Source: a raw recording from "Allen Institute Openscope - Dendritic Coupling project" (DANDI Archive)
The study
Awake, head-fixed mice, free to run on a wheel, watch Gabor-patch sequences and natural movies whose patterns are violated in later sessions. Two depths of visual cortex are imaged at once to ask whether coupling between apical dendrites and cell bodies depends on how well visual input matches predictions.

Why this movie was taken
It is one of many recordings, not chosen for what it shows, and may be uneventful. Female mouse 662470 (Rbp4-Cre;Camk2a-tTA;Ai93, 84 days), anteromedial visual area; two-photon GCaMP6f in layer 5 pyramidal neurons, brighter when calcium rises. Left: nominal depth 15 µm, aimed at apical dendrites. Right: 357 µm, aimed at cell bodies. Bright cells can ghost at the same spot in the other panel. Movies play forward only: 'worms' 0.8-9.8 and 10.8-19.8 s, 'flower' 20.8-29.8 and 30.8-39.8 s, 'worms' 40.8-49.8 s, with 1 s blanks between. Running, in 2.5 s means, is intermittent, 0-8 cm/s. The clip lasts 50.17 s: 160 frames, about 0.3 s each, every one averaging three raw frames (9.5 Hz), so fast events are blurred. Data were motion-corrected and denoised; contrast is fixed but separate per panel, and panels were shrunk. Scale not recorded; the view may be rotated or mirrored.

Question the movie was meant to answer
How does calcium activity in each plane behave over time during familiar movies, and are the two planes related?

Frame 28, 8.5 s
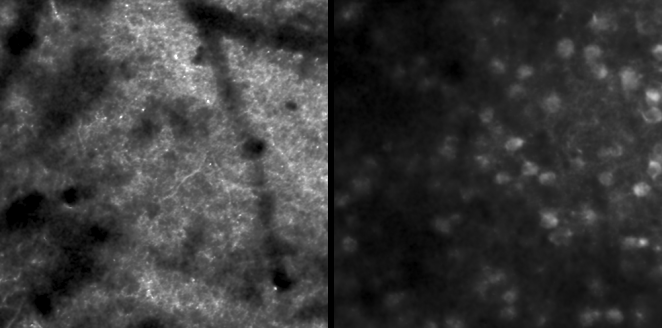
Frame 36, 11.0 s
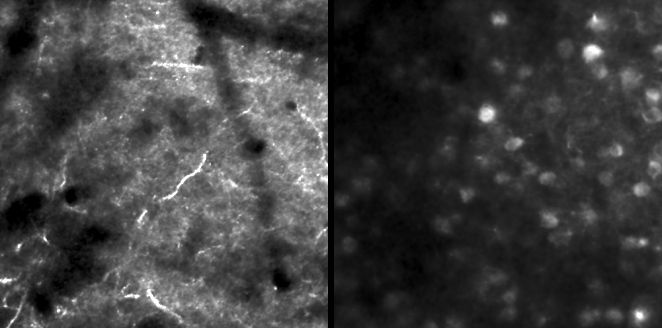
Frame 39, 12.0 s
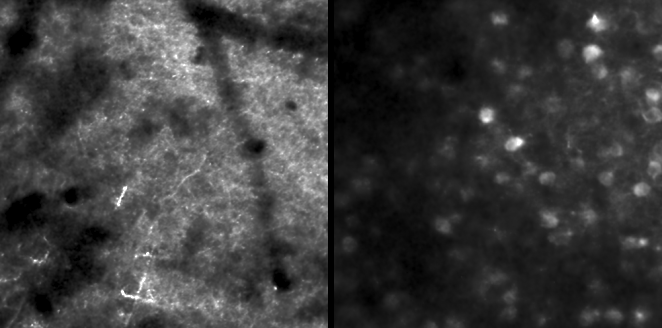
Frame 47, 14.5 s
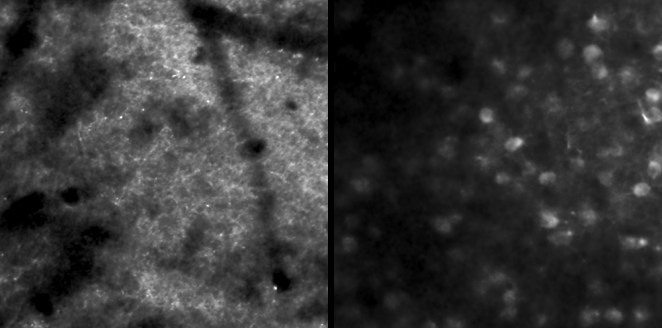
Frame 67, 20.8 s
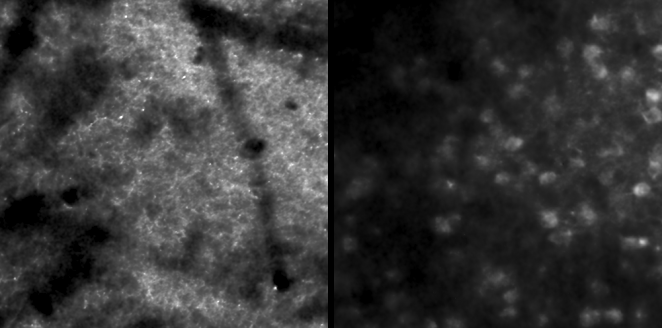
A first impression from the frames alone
The central tuft branch is faintly visible for seconds before its bursts at movie onset. Frames: the branch that flares at 11.0, 30.9-31.2 and 41.3 s can already be made out as a thin faint line at 8.5-9.8 s, 28.4-30.0 s and about 38.5-40.1 s. It is not evident at 6.9 s, or at 18.6-20.8 s before the one onset with no burst. Inference: low-rate activity may build in this tuft late in a movie and through the blank, which could carry timing or anticipation of a familiar sequence. Established knowledge: layer 5 tufts receive much long-range feedback, a plausible source. Alternatives are running-related arousal, an axial shift that brings the branch into focus, or a weak visual response late in both movies. The line is very faint and I judged it by eye.

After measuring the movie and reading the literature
Faint pre-burst glow is probably a denoising echo
A nerve-cell branch does look faintly lit for about three seconds before each of its three bursts, but a matching glow follows each burst and similar glows flank most bursts in all six recordings, so it is most likely an echo from noise-removal software and not anticipation, although the unprocessed data needed to prove this were not available.

The test that would settle this, the same branch in the undenoised stack, could not be run. The glow is seen; its cause is inferred.

The question was whether a layer 5 tuft branch begins low-rate activity seconds before its bursts near movie onset, as an anticipatory signal might. The brightening is in the pixels before 3 of 3 bursts. Branch fluorescence minus flanking neuropil rises from about 65-80 to 90-110 raw units at about 7.3, 28.0 and 38.4 s and stays raised until bursts at 10.4, 30.6 and 41.0 s. It is near 65 before the one burstless onset (images).

Its timing argues against a neural cause. A matching dim pedestal follows 3 of 3 bursts; the edges lie 8-10 clip frames before and 9 after. A symmetric smear of the bursts fits best at 10 frames each side (R2 0.595), against at most 0.25 for shifted bursts. Ten clip frames are 30 raw frames.

If denoising builds each frame from about 30 frames on either side, other sharp events should carry the halo, whatever the stimulus. In apical panels they mostly do: 250 of 276 burst-onset groups across 6 of 6 movies, including the Gabor recording. The drop after bursts is steepest at 9-10 frames in 6 of 6, and the step does not depend on the selection window. Burst-free alignments show nothing. In the one 11.2 Hz movie the half-rise comes at 2.44 s, against 3.00 s here, at 9.1 and 9.5 frames. The frame count is nearly kept and the duration is not, as expected of processing.

Several results are less tidy. One soma panel of six is not significant (p = 0.09). Two apical panels are weak. Of 21 single structure-events, 2 fall. Bumps at 24.6-26.2 s and 47 s have no burst in this branch.

Running explains under 5% of the variance, and in-plane shifts are at most 0.1 px; axial position was not measured. Our own three-frame averaging reaches only one frame. After removing the modelled echo, residuals are -7, -1.5 and +8.8 units, with no consistent build-up. The missing glow before 20.8 s follows from there being no burst to echo.

The record says 'denoised-movies' without naming an algorithm. A DeepInterpolation-type method is my inference; its paper was not readable. The nearest opened paper, SUPPORT, states that such methods predict a frame from past and future frames and become biased for fast signals. No paper on this dandiset was found.

The practical lesson, for the six clips measured, is that weak activity within about 30 raw frames of a burst should not be read as preceding it. The bursts themselves were not tested.

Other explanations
1. Anticipatory or late-movie low-rate tuft activity, about 4%. For: the rise precedes 3 of 3 bursts and is absent before the 1 burstless onset. Against: leakage predicts the same absence; the edge is locked to the burst, mirrored afterwards in 3 of 3, and also found around unrelated bursts and in Gabor blocks. With 3 bursts in one branch, anticipation could not be established anyway. Average over all session onsets was not testable.
2. Weak real activity on top of the leak, or leak from dim crossing branches, about 3% as main cause. Leak-corrected pre-burst residuals are -7, -1.5 and +8.8 units (residual SD 9.7): no consistent rise. The 24.6-26.2 s bump could be this.
3. Running or arousal, about 0.5%. Running alone gives R2 0.048; adding it to the leak model changes R2 from 0.595 to 0.600 (speed known only in 2.5 s means, pupil not available).
4. Motion or focus, about 0.5%. In-plane shifts are at most 0.1 px. Axial drift was not measured, but it would not flank different branches' bursts symmetrically.
5. Our three-frame averaging smears at most about one clip frame, not ten. Gamma and 8-bit display scaling act within a frame and cannot create a time window.
6. GCaMP decay could add to the post-burst side but cannot act before a burst.

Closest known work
Nearest opened: PMC10555843 (SUPPORT, passages). It states that DeepInterpolation and DeepCAD-RT predict the current frame from past and future frames and become highly biased when signals change fast relative to the imaging rate. Same mechanism. The passages read do not show a 3 s two-sided pedestal around dendritic GCaMP bursts. What is left is only a measurement of such a halo in this dataset, which is a caution about data and not biology.
- PMC9931589 (DeepCAD-RT, passages opened): DeepInterpolation uses interframe correlations and has a model pretrained on Ai93 data. Plausibility only.
- PMC11519979 (DeepVID v2, passages opened) and PMC12552699 (FAST, passages opened): spatiotemporal trade-offs and over-smoothing in self-supervised denoisers.
- PMC8833814 (DeepInterpolation itself): not in the open collection, so its 30+30 frame input is recalled, not checked.
- PMC6974354 (L5 tuft-soma coupling, abstract only): widespread correlated tuft transients. Fits the bursts, not the pedestal.

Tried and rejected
- Whole-plane map correlation of burst and pre-burst images gave r = 0.26-0.50 but was confounded by neighbouring bursts and neuropil; not relied on.
- Single structures bursting away from onsets: 19 of 21 structure-events rise, 2 fall, with repeated bursts contaminating baselines; I relied on averages over isolated bursts.
- The first permutation script crashed and was rerun.
- Onset-group counts differ between checks (32 in main) and 28/32 (36) because a check also required a full post-burst window.
- Per-onset step location is noisy in the two weak movies (30%, 37% within lags -10 to -8; chance 20%), against 66-94% in the other four. The half-rise CI in rec_15985727 is very wide (-16.9 to -10.1).
- Several literature searches for DeepInterpolation returned unrelated papers.

